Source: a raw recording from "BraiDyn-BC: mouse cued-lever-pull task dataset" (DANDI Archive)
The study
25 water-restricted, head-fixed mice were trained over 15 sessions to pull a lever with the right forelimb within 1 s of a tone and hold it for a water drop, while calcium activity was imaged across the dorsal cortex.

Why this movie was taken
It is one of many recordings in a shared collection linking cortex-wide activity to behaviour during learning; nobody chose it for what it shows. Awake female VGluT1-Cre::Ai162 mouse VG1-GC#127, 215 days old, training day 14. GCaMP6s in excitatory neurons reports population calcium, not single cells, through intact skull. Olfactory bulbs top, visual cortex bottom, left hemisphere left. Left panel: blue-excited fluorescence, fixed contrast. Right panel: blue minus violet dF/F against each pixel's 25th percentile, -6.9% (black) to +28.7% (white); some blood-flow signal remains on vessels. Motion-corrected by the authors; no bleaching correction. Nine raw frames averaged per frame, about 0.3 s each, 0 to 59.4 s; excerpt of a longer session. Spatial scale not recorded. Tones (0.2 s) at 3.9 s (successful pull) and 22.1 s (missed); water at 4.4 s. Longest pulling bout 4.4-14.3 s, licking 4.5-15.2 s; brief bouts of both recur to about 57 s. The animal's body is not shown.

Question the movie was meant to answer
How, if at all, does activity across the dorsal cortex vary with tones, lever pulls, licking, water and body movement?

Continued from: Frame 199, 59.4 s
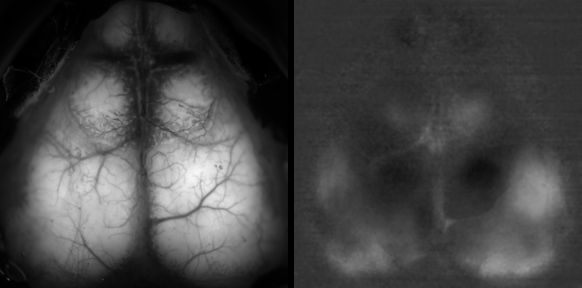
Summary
Excitatory neurons admit calcium when they spike, so GCaMP6s reports pooled regional activity, prolonged by sensor decay. Here the cortex moved through brief, mostly bilateral states. The broadest task-linked response, left-biased in lateral and frontal motor cortex, peaked at 5.1-5.4 s, after the first tone, pull and water, and its frontal and lateral parts had lost about 70% by 7.5 s although pulling and licking continued. The missed tone at 22.1 s met a sensorimotor cortex at its floor and drew little early response.

Frontal-lateral bursts recurred with recorded pulls or licks near 17.7, 19.5 (licks only), 26.1 and 34.2 s, and a cortex-wide one at 40.2 s; others at 42.9, 43.8 and 51.3 s had neither. The paired parietal patches, probably limb or trunk cortex, were active during or soon after most pulls. Retrosplenial and medial frontal cortex surged at 37.2 and 48.9 s as pulls began. Posterior, probably visual, cortex often varied separately. The image stayed in register and the bursts were nearly as large before blood correction, so displacement or blood signal is unlikely to be their main source, though veins carry residual signal.

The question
The movie answers this partly. Activity clearly varies by region, and the rewarded trial recruited cortex strongly, whereas the missed tone did not (22.2 to about 23 s), and licking after the miss brought only modest activity. That suggests pulling or reward matters more than the tone, but there is one trial of each, brain state differed, and tone, pull and water fell within about 0.5 s; lateral cortex was already rising at 3.6-3.9 s. Frontal and lateral cortex follow onset more than maintained pulling or licking, while parietal cortex follows pulls more closely. Large bursts can coincide with pulls and licks, often starting just before contact, but also occur without them, so recorded task actions explain only part. Whisker and face movement are not shown.

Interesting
1. Visual cortex was at the display floor at 43.5-43.8 s as frontal-lateral cortex fired. Violet-excited light did not dim there, which argues against delayed blood volume; active suppression or lost drive is more likely. Confidence is moderate. Calcium-independent fluorophore controls and recordings from visual interneurons would separate these.

2. Parietal cortex rose with or after pulls at 17.6, 27.9, 30.0, 34.3, 40.2, 52.7 and 56.2 s, lagging frontal cortex by about 0.6 s in the last two, but did not rise with the bursts lacking pulls at 19.5, 43.8 and 51.3 s. It also rose without a pull at 15.9 and 24.0 s. The timing is fairly secure; limb feedback as cause is a guess. Paw video and brief frontal silencing would test it.

3. The bursts at 42.9, 43.8 and 51.3 s came without a recorded pull or lick, and similar brief bursts appear in this mouse on day 11 and in another mouse at rest. Unseen face or whisker movement, preparation or aberrant synchrony known from some GCaMP6 lines (PMC5604087) are rivals; confidence is low. Face video with local field potential recording would separate them.

